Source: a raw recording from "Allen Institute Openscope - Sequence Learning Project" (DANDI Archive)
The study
Head-fixed mice on a running wheel passively watch three 2 s greyscale natural movie clips (A, B, C) while two-photon microscopy images four visual cortical areas at two depths each. Random-order sessions precede and follow training with the fixed sequence A-B-C. The study asks whether cortical neurons come to predict a learned sequence, and whether this is common to several areas.

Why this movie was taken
It is one of many recordings, not chosen for what it shows; a random-order session with no earlier training on record. Awake female mouse 677038, 92 days old, Cux2-CreERT2;Camk2a-tTA;Ai93: GCaMP6f in upper-layer excitatory neurons, brighter when a cell fires. Anteromedial visual cortex (AM), 265 µm deep, 50 min into the session. Left: fluorescence. Right: same field as dF/F over each pixel's median in this clip, 0 to +144%; flickering speckle is noise. 142 frames over 59.26 s, 4 raw frames averaged each (about 0.4 s), so fast events are blurred. Raw pixels 1.21 µm, shrunk 1.55-fold. Fixed contrast, smoothed, motion-corrected. Running speed 0 throughout. Onsets (s): A 12.8, 22.8, 42.9, 46.9, 58.9; B -1.2, 2.8, 6.8, 10.8, 52.9; C 8.8, 16.8, 24.8, 30.8, 38.9, 44.9, 50.9, 56.9; other 2 s slots grey.

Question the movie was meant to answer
Which cells, if any, change in fluorescence, when, and is there any relation to the clips or grey screen?

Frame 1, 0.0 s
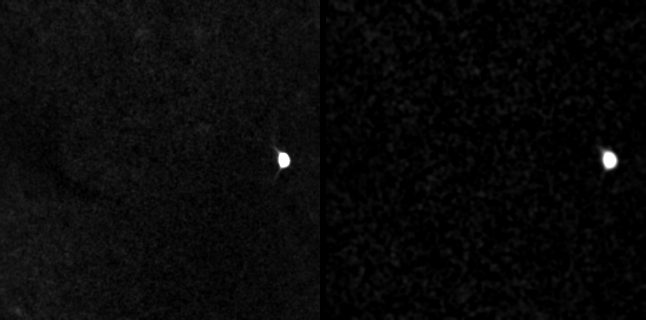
The field is a sheet of upper-layer excitatory neurons in AM, a higher visual area, and at this moment one of them is strongly active while its neighbours are near silent. In this mouse, Cux2-CreERT2 and Camk2a-tTA restrict GCaMP6f to upper-layer pyramidal-type cells; 265 µm is probably deep layer 2/3 or near layer 4. When such a cell spikes, voltage-gated channels admit calcium, which binds GCaMP6f and brightens it; pumps and buffers then clear the calcium, so the signal outlasts the spikes by several hundred milliseconds or more. In other work, upper-layer cortical firing is sparse, so a mostly dark field is expected.

The mouse is still and has no recorded sequence training, so the random clips test ordinary visual responses and spontaneous firing before any A-B-C order could be learned.

Clip B has been on for 1.2 s. The active neuron's soma saturates both panels, placing it well above its own median, and calcium signal extends into two thin processes, probably proximal dendrites. Its rise happened before recording began, so B may have driven it, or the firing may be spontaneous or started earlier; the later B presentations can test this. Elsewhere only noise-level flicker appears, though weakly labelled or silent cells would look equally dark.

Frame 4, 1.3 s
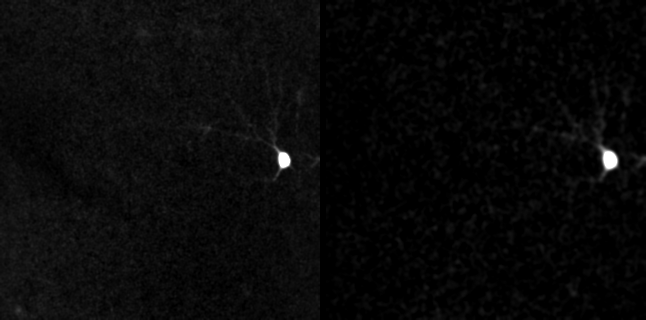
The active neuron has probably fired a fresh burst of spikes just after clip B gave way to grey at 0.8 s. Calcium signal in its processes is weak at 0.4 s and slightly stronger near the soma at 0.8 s. By 1.3 s several branches light up together, fanning out from one pole, with a shorter process at the opposite pole. This branching supports the earlier reading of these processes as dendrites.

In other pyramidal cells, spikes travel back into the dendrites and open voltage-gated calcium channels there, so near-simultaneous filling of many branches fits a burst better than input to one branch. A small focus shift could also bring dendrites into view. The saturated soma cannot show whether its own calcium rose further.

An offset response to B or spontaneous firing are both possible. No other soma clearly joins in, so grey onset did not visibly recruit the local population.

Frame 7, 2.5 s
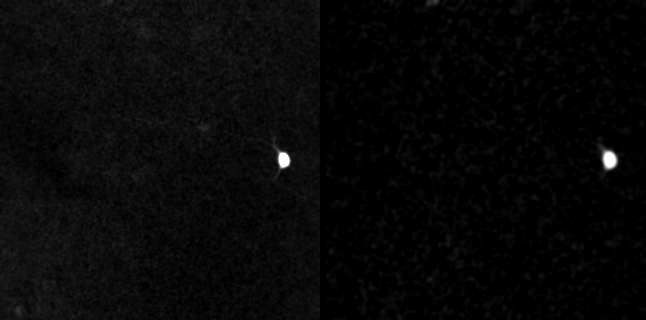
The active neuron is clearing the calcium from its burst, and its dendrites recover before its soma does. The distal branches are already fainter at 1.7 s. By 2.1 s little remains beyond the short stubs at each pole, and these are weaker still at 2.5 s. In other neurons, thin dendrites shed calcium faster because they have more membrane, and so more pumps, per unit volume. Their weaker signal would also drop into the noise sooner, and the soma, still saturated, may be falling unseen.

The fade over about a second fits GCaMP6f decay after a brief burst, with no sign of another large one. Dim neighbouring structures stay visible throughout, which makes the focus shift raised earlier less likely.

All of this happens during grey, so the signal is probably left over from earlier spikes. A small spot brightens at the field edge at 2.5 s, possibly another cell, but one frame cannot separate it from noise. B returns at 2.8 s.

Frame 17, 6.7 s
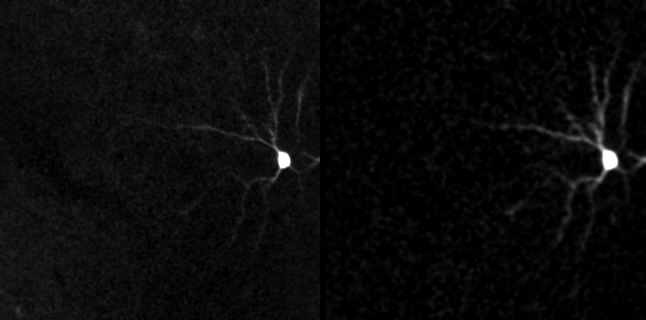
The bright neuron spends the second B clip recovering and then fires twice more, the first time clearly in grey. B runs from 2.8 to 4.8 s, and over that time the soma drops below the dF/F ceiling and keeps fading, with no dendritic signal, so calcium removal outpaces any new entry. B could be suppressing it, but simple decay explains this equally well.

Faint dendritic signal reappears by 5.5 s and the soma brightens to 5.9 s, then both fall back by 6.3 s, so this was a separate short burst in grey. By 6.7 s branches radiate from both poles, more extensively than at 1.3 s, so a second, much larger spike train has begun within one step. B returns at 6.8 s, and 0.4 s averaging lets the 6.7 s frame reach that onset, so B cannot be excluded as a trigger. Its earlier onset at 2.8 s drew no burst, which leaves spontaneous firing plausible.

A faint mid-field patch, visible at 4.2 to 4.6 s and 5.5 to 5.9 s, may be another weakly active cell. A cut-off cell at the field edge brightens at 3.8 s, 1.0 s into B, and fades by 4.6 s; a B response is possible but needs a repeat.

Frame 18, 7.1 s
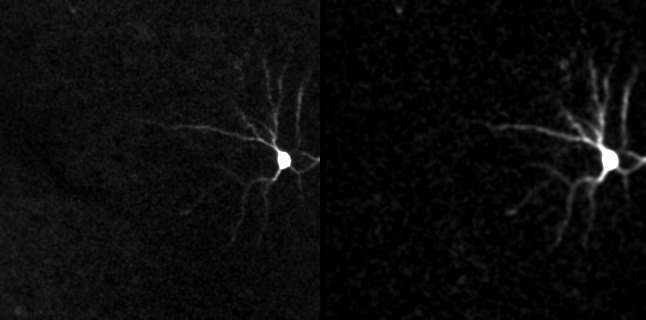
The neuron is firing a strong spike train across B's onset and is still adding calcium faster than it clears it. Its dendrites were empty at 6.3 s and filled by 6.7 s, and signal now strengthens further, most in the trunks next to the soma, which approach the display ceiling at both poles, and also in most side branches. A gain shared across so much of the tree again favours back-propagating spikes over local synaptic input.

B may have started or added spikes: in mouse visual cortex, responses can begin within about 100 ms, and GCaMP6f rises quickly enough to show them. But the train may equally have begun just before B, and 0.4 s averaging blurs the boundary, so these frames cannot separate B drive from spontaneous firing. The B onset at 2.8 s, when calcium only fell, argues against reliable drive.

No other soma clearly joins in, so B's onset has not visibly recruited the neighbours.

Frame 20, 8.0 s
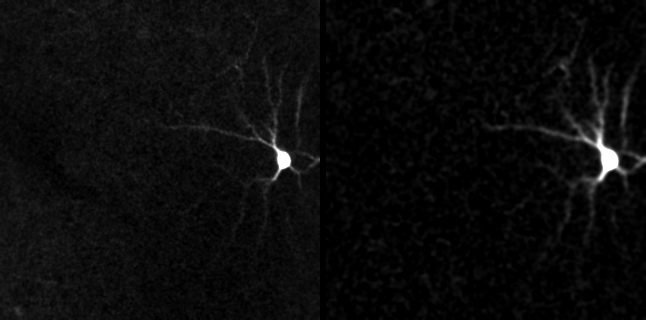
The active neuron has passed its calcium peak and is now clearing it while B is still on screen, so this clip is not sustaining the spike train. Most branches peak at 7.1 to 7.6 s and dim by 8.0 s. The thin side branches off the lower pole fade first, while the trunks stay bright and the soma stays saturated. The decline is slower than after the first burst, when little beyond short stubs remained after 0.8 s. A larger calcium load could explain that, as could a few continuing spikes.

One distal, branching process, first visible at 7.1 s, peaks at 7.6 s and stays clear at 8.0 s. It may be a local calcium signal or a neurite of another cell; fixed structures elsewhere look unchanged, so a focus shift is not needed to explain it. A forked process at the field edge rises and falls with the neuron's branches, as it did at 1.3 s, and one limb runs to the base of the soma, so it probably belongs to the same tree.

Calcium has now fallen during two B presentations, which weakens the case for sustained B drive, though a brief onset response remains possible. No other soma clearly responds.

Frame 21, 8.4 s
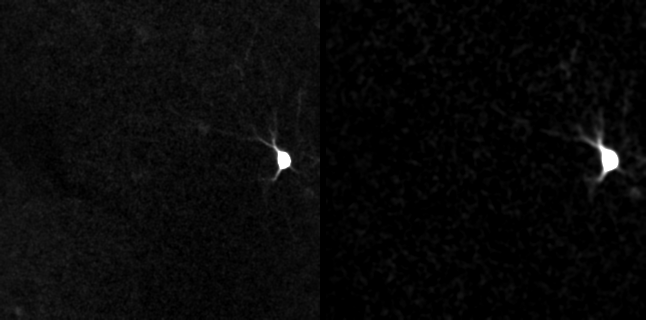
The active neuron's dendrites lose more than half of their signal within a single 0.4 s step, as expected once spiking stops. From 7.1 to 8.0 s they faded slowly, yet by 8.4 s the long side branches are nearly gone and mainly stubs remain at the poles, with the soma still saturated. A few spikes probably sustained calcium until about 8.0 s; after their end, pumps in thin dendrites can empty them this fast, and the branches fell at a similar rate after the burst at 1.3 s.

A shift in depth is unlikely, because the surrounding tissue and other fixed structures keep the same appearance through this step. As the branches vanish, a faint rounded patch appears beside the neuron. It may be a neighbouring cell, partly out of the plane, that has begun to fire.

B is still on, 1.6 s after its onset, so a late response by this neighbour is possible, but one appearance cannot show it. C starts at 8.8 s.

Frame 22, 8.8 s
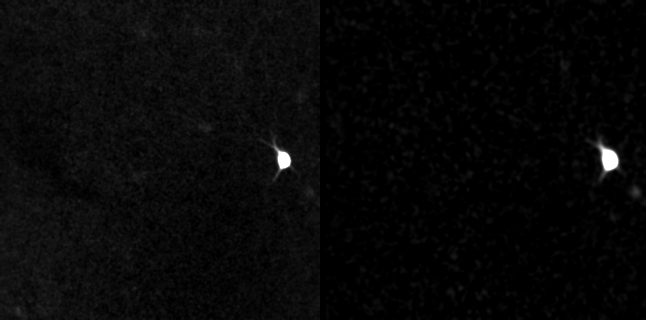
The active neuron goes on clearing its calcium as B ends and C begins at 8.8 s, with no sign of a new burst. The remaining side branches sink into the noise, and the stubs at both poles shorten and dim while the soma stays saturated. This continued, graded loss is what pumps would produce once spiking stops.

The faint rounded patch beside the neuron persists and becomes slightly clearer, so it is a real structure rather than noise. It is probably a neighbouring cell, partly out of the plane, whose calcium is rising modestly. Its signal began late in B, before C, so C onset cannot have started it.

This frame is too close to C's onset to test a response to that clip.

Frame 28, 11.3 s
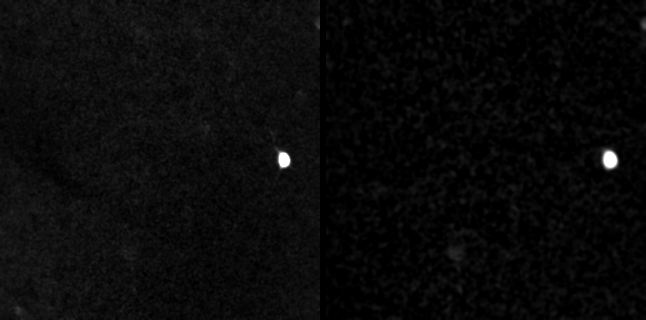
The active neuron spends all of clip C (8.8 to 10.8 s) clearing calcium from its last spike train, so C triggers no visible burst. Its dendritic stubs shorten steadily at both poles, and by 11.3 s dF/F shows almost only the soma. The soma still saturates, but its bright outline shrinks, as expected if pumps are lowering calcium there too, although a few spikes could hide in the saturated soma.

B returns at 10.8 s, and half a second later the neuron is still dimming. That weakens the brief onset response I left open at 7.1 and 8.0 s.

The patch beside the neuron decays over about a second from C onset, as after a short burst, so C did not sustain it. The cut-off edge cell seen at 3.8 s brightens at 9.7 and 10.5 s, within C, and again at 11.3 s as B starts. Its firing is therefore not limited to B. A dim, diffuse mid-field patch appears from 10.5 to 11.3 s. It may be a weakly active or out-of-focus cell, and it probably starts before B.

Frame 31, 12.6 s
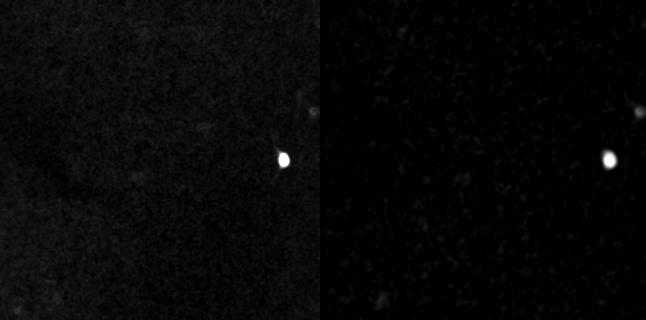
A second neuron begins to fire near the end of clip B, while the first keeps clearing calcium. The newcomer's soma lies at the field edge, close to the active cell. It is barely detectable at 12.2 s and distinct by 12.6 s, with a dim centre and brighter rim. GCaMP is usually kept out of the nucleus, so this ring supports a real cell body. B has been on for about 1.8 s, so a late-clip response is possible, as is spontaneous firing.

The rest of the field dims slightly over the same interval. The unlabelled lumen of a blood vessel dims as much as the tissue, so stray light from the screen is a likelier cause than falling neuropil calcium, and the newcomer brightens against it.

The first neuron's soma shrinks slightly within its saturated outline and its dendrites show no new burst, so this B presentation also fails to drive it visibly.

The diffuse mid-field patch has largely faded by 12.2 s. The cut-off edge cell peaks at 11.8 s, 1.0 s into B, the same delay as at 3.8 s. A response to one B scene is possible, but this cell did not respond clearly to B at 6.8 s and also fired during C.

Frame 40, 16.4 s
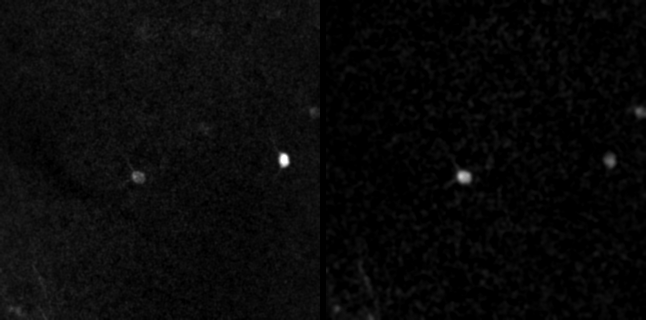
A third neuron, mid-field, fires during grey, its soma jumping from barely detectable at 16.0 s to bright at 16.4 s. GCaMP6f signal fills a ring around its dim nucleus and reaches into a thin process, probably a dendrite, so a short burst is likely. The jump precedes C (16.8 s) and comes about 1.6 s after A ends, so spontaneous firing is the simplest reading. The same cell brightened more weakly at 13.0 to 13.4 s and faded by 14.3 s. That signal was already present 0.2 s after A's onset, so A could have driven it only with a very short delay. The faint mid-field patch of 4.2 to 5.9 s lay at this soma too, so it was probably this cell.

The edge neuron fades during A and returns at 16.4 s. The two cells were also active together at 13.0 to 13.9 s, so their repeated pairing could reflect shared input, although chance remains possible.

The first neuron finally falls well below the dF/F ceiling, declining smoothly through A and grey, so A does not visibly drive it.

A long thin neurite in a far corner emerges by 15.1 s, just after grey begins, and is sharper than the slight background rise.

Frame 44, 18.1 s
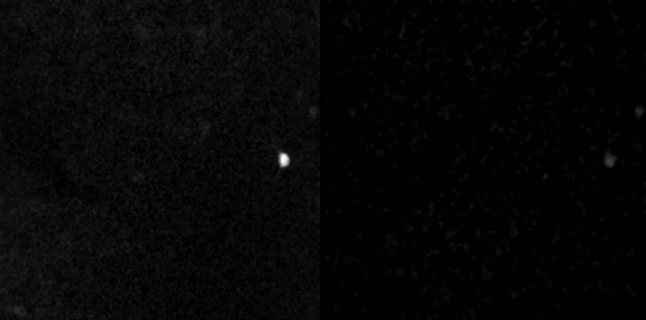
The third neuron clears the calcium from its burst in little over a second, and C, which starts at 16.8 s, does not re-excite it. Its thin process is lost by 16.8 s, while the soma fades stepwise and reaches noise by 18.1 s, as expected after one brief burst.

The edge neuron follows a different course, staying bright until about 17.7 s and dropping by 18.1 s. It probably fired more spikes early in C, but its rise preceded C, so the clip may not have caused them. This divergence weakens the case for shared input to the two cells.

The tissue around them also dims through C, as it did late in the previous B. The unlabelled blood vessel dims by the same amount, so the likely cause is the changing brightness of the screen leaking into the microscope, not quieter neuropil. The change is only a few percent, too small to explain the edge cell's drop. The first neuron keeps declining slowly with no new burst, and the corner neurite has faded by 16.8 s.

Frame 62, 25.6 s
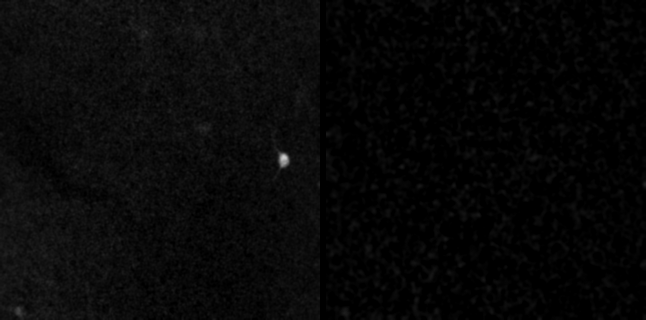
Two neurons fire in grey, and one of them fires again through A. The third, mid-field neuron gives another short burst at 19.8 to 20.2 s and clears it by about 21 s; a structure at the field edge lights up briefly at 20.6 s. A fourth neuron, in a far corner, is faint at 20.6 s, bright at 21.9 s and at the dF/F ceiling by 22.3 s, before A starts at 22.8 s, so A did not trigger its strongest firing. It falls to less than half by 23.5 s, then fires again to a second, smaller peak at 24.4 s, 1.6 s into A. A late A response is possible, as is a continuing spontaneous episode. By 25.2 s, just after C began at 24.8 s, it is near noise. Its spiking stopped either by chance or by suppression, which needs another A-to-C switch to test.

The first neuron reaches its own median by about 21.9 s, yet its soma and a thin dendrite remain visible in raw fluorescence. Its soma decays with a time constant of roughly 2.6 s, against about 0.4 s in the third cell. It may hold much GCaMP6f, which buffers calcium, or fire sparse hidden spikes.

A diffuse patch appears at 22.3 to 22.7 s in grey, and the edge neuron is gone by 19.3 s.

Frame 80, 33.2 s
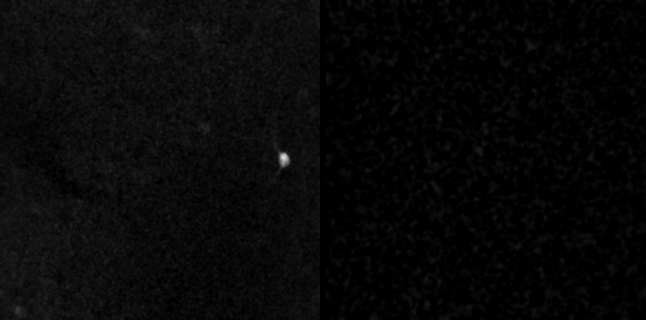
The fourth neuron, in the far corner, keeps switching between firing and silence, and its timing argues against simple suppression by C. Near noise at 25.6 s, its soma jumps by 26.1 s, 1.3 s into C and before C ends at 26.8 s. It stays bright across the change to grey and rises again to 27.7 s, so spikes continued after the clip. By 29.0 s it has nearly cleared this calcium, although the screen is still grey. Two smaller rises follow in the next C, at 31.1 s, only 0.3 s after its onset, and at 31.9 s, and both are gone by 32.8 s.

Firing during two C presentations contradicts the suppression I suggested at 25.6 s. A C response is possible, with activity 1.1 to 1.3 s into both clips, but this cell also fired strongly in grey before A and at 27.7 s. Fluctuating spontaneous firing fits as well.

The first neuron stays near its own median with no burst, and the edge and third neurons remain silent. The tissue background again dims late in each C, while it stays comparatively steady in grey.

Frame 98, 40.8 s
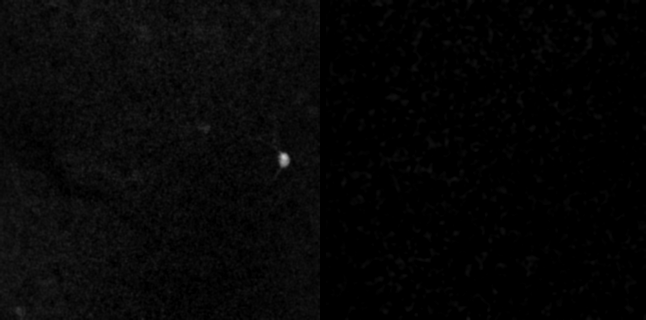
The longest grey period so far (32.8 to 38.9 s) contains strong firing by three neurons, which supports spontaneous activity over clip drive. The third, mid-field neuron fires weakly at 33.6 to 34.5 s. The fourth, far-corner neuron is weakly active from 33.6 s and jumps to the dF/F ceiling at 36.6 s, so a larger burst probably came on top of sparse spikes; it matches the burst this cell fired in grey before A. By 38.2 s its calcium is almost cleared, still in grey.

The edge neuron begins to brighten at 36.1 s and jumps at 36.6 s, in the same step as the fourth. It partly recovers by 37.8 s and then fires a second burst at 38.2 s, when the fourth is quiet. Its earlier activation coincided with the third neuron's; shared internal input or chance could explain either pairing.

C starts at 38.9 s, and no cell starts a new burst by 40.8 s; only the edge neuron's fading signal remains at first. The fourth neuron's silence weakens the C response considered for it. The first neuron stays near its median.

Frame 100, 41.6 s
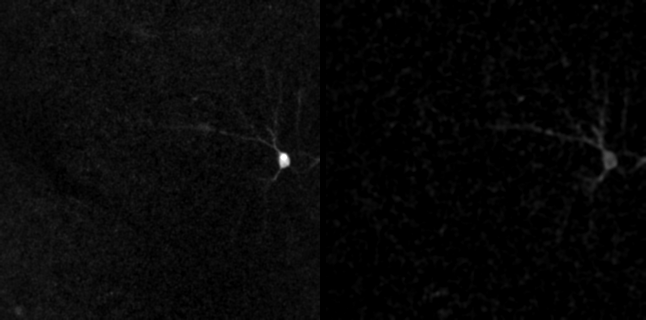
The first neuron fires again after more than 30 s without a visible burst, and it does so in grey, soon after C ends at 40.9 s. Its dendrites are indistinguishable from noise at 41.2 s, but by 41.6 s calcium signal fills branches at both poles, including one long process, while the soma brightens in both panels. The spikes probably came as a brief burst that invaded the tree within one 0.4 s step, in fewer numbers than at 6.7 s, since the soma rises far less. With its soma and several branches rising together, a focus shift is a poor explanation.

The bursts at 1.3, 5.5 to 5.9 and 41.6 s began in grey after a clip, while the largest, at 6.7 s, straddled B's onset. C gave way to grey at 18.8, 26.8 and 32.8 s without a burst, so a reliable offset response is unlikely and spontaneous firing remains plausible.

The forked process at the field edge brightens too. It has lit up in every burst of this neuron and never clearly without it, so it probably belongs to the same dendritic tree, although a neighbour firing in step cannot be excluded.

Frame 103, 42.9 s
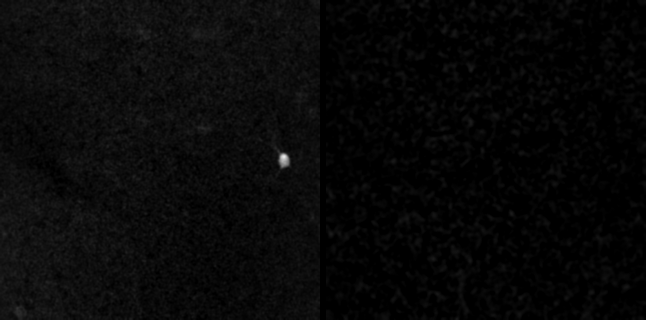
The first neuron clears its calcium quickly and does not fire again before A begins at 42.9 s, so the event at 41.6 s was a single brief burst. Its long branches, with the forked process at the field edge, are lost or nearly so by 42.0 s, with only short stubs left in raw fluorescence, while the soma holds a weak signal then, a trace at 42.4 s and almost none by 42.9 s. Dendrites emptying before soma repeats the order seen after the first burst. The graded somatic tail supports real calcium entry, because a brief focus shift should end in every part at once.

This recovery, with a time constant near 0.5 s, makes calcium buffering by abundant GCaMP a poor sole explanation for the slow decline after the long train: a larger calcium load or continued sparse spikes now look likelier.

The current frame is too close to A's onset to show a response.

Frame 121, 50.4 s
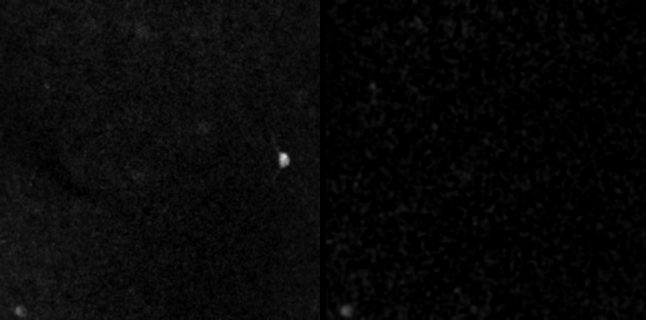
The edge neuron fires in A, then C, then A again, so its activity is not specific to one clip. Its soma is slightly above its median from 43.3 s, soon after A starts, and stays there as C replaces A at 44.9 s. A clearer burst peaks at 45.8 s, 0.9 s into C, and has cleared by 46.7 s. Another peaks at 47.9 s, 1.0 s into the next A, and has cleared by 48.3 s, before grey. A scene about a second into each clip could drive it, but it faded during A at 12.8 s, was not seen in A at 22.8 s or C at 38.9 s, and fired more strongly in grey at 36.6 s. Fluctuating spontaneous firing explains this at least as well.

The fourth, far-corner neuron follows its own course, quiet through A, C and A, then weakly active from 49.2 s and brighter at 50.4 s. This again favours firing in grey, although A offset at 48.9 s could contribute.

The first neuron stays near its median, so neither A nor C visibly drives it.

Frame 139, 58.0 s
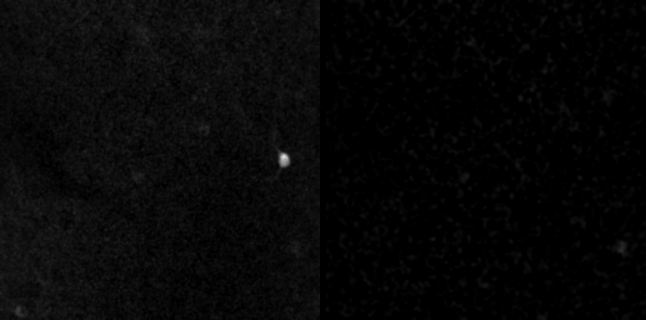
Several neurons at the field edge fire within a second of each other in grey, in an event that leaves the first neuron out. By 55.1 s, only 0.2 s after B ends, signal fills a long process that passes beside the first neuron and thickens toward a bright edge structure, probably its parent soma or trunk; the third, mid-field neuron flickers weakly then too. A corner soma, with a thin process beside it, lights up at 55.5 s, and a separate edge soma at 55.9 s. The first two edge cells are near baseline by 56.7 s and the last fades by about 57.6 s, so short bursts are likely. A B offset response, shared input and chance all remain possible; B offsets at 4.8 and 8.8 s showed no such event.

The fourth neuron, already active in grey, fires a fresh burst at 52.1 s, 1.2 s into C, then fades by 53.0 s. This delay matches its firing at 26.1 and 31.9 s, but it was silent in other C presentations.

A diffuse patch, probably an out-of-focus cell, is visible from 53.0 s, too close to B onset for B to be the clear cause, and again from 57.2 to 58.0 s, in C. It also appeared in grey at 22.3 s, so clip drive is not established.

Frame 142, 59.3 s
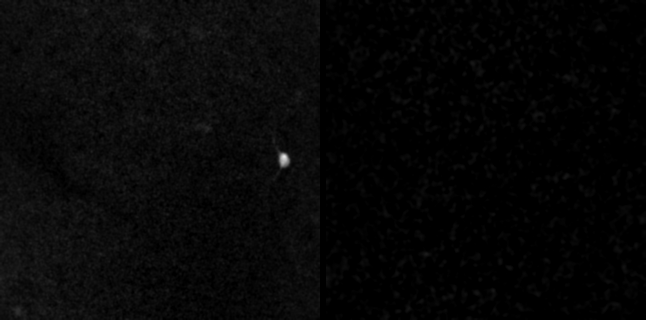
The local population is quiet as C ends and A begins at 58.9 s. The out-of-focus cell visible at 58.0 s clears its calcium over the next two time steps, weaker at 58.4 s and lost in noise by 58.8 s. Its firing therefore probably stopped while C was still on, which argues against sustained C drive but not against a brief response to one scene. No soma stands out at 59.3 s, too early in A to test later responses. The first neuron stays bright in raw fluorescence but at its own median, so that brightness again reflects no new burst.

Across the minute, a few neurons fired in separate episodes, several starting in grey, and none followed a clip reliably. Sparse spontaneous activity is the simplest account. The one change that did follow the clips, a field-wide dimming and brightening of a few percent, is as large in the unlabelled vessel as in tissue and is probably screen light. With so few repeats, weak or unreliable visual responses cannot be excluded.

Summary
Upper-layer excitatory neurons in AM fire sparsely. Spikes admit calcium that brightens GCaMP6f, then pumps remove it. The first neuron was already active at 0.0 s and probably burst again at 1.3 s and at 5.5 to 5.9 s, in grey. Its largest spike train began between 6.3 and 6.7 s, around B's return at 6.8 s, and filled its dendrites until about 8.0 s. The branches emptied by about 11 s, but its soma reached its median only near 21.9 s. A brief burst at 41.6 s cleared within about a second.

Other cells fired in separate episodes: the edge neuron at 12.6, 16.4 to 17.7, 36.6, 38.2, 45.8 and 47.9 s; the third, mid-field, at 13.0, 16.4 and 20.2 s, and weakly at about 5.5 and 33.6 s; the far-corner fourth at 22.3, 24.4, 26 to 28, 31 to 32, 36.6, 50.9 and 52.1 s. A cut-off edge cell fired at 3.8, 9.7 to 10.5 and 11.8 s, and three edge structures between 55.1 and 55.9 s. By 59.3 s no soma stood out. Most of the sheet stayed dark, so those cells were silent, weakly active or poorly labelled; imaged GCaMP6f events favour short, high-rate bursts over single spikes (PMC8285106).

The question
The movie partly answers it. A few cells clearly change, but no cell follows a clip, its offset or grey reliably. Several bursts began in grey: the first neuron's at 1.3, 5.5 and 41.6 s, the third's at 16.4 and 20.2 s, the fourth's at 22.3 and 36.6 s. The candidates for clip responses are weak. The edge neuron peaked about 1 s into A at 47.9 s but also 0.9 s into C at 45.8 s and in grey. The fourth fired 1.1 to 1.3 s into three of eight C presentations, but often in grey too. The cut-off edge cell peaked 1.0 s into B twice, but not clearly in two other B presentations, and fired in C.

What does follow the clips is the whole field, which dims through A, brightens early in B, and dims late in B and C, by a few percent. The unlabelled vessel changes as much as tissue, and another area of the same mouse shows the same time course, so this is probably screen light, not neuropil calcium. Spontaneous firing is the simplest reading for the cells. Few repeats, 0.4 s averaging and early soma saturation leave weak responses possible. Sequence learning is not tested.

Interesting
The first neuron is bright even at its median (40.8, 59.3 s), and its soma then looks filled, whereas the third shows a ring at 16.4 s. In other work, nucleus-filled GCaMP neurons show altered calcium activity (PMC9699699). Confidence is moderate for brightness, low for nuclear filling; unsmoothed depth stacks and a nuclear label would test it.

The same cell's soma recovered over more than 10 s after the long train, with a time constant near 2.6 s, but near 0.5 s after the burst at 41.6 s. A large load slowing calcium removal, or hidden spikes, could explain this. The difference is clear, its cause is not; unsaturated imaging with patch recording would separate them.

Cells sometimes fire together: edge and third at 13.0 and 16.4 s, edge and fourth at 36.6 s, three edge cells near 55.5 s. The forked process beside the first neuron lit up with all its bursts and is probably its own dendrite, so it is not counted here. Shared internal input is possible, but confidence is low. Longer recordings with pupil tracking and time-shuffled controls would test it.

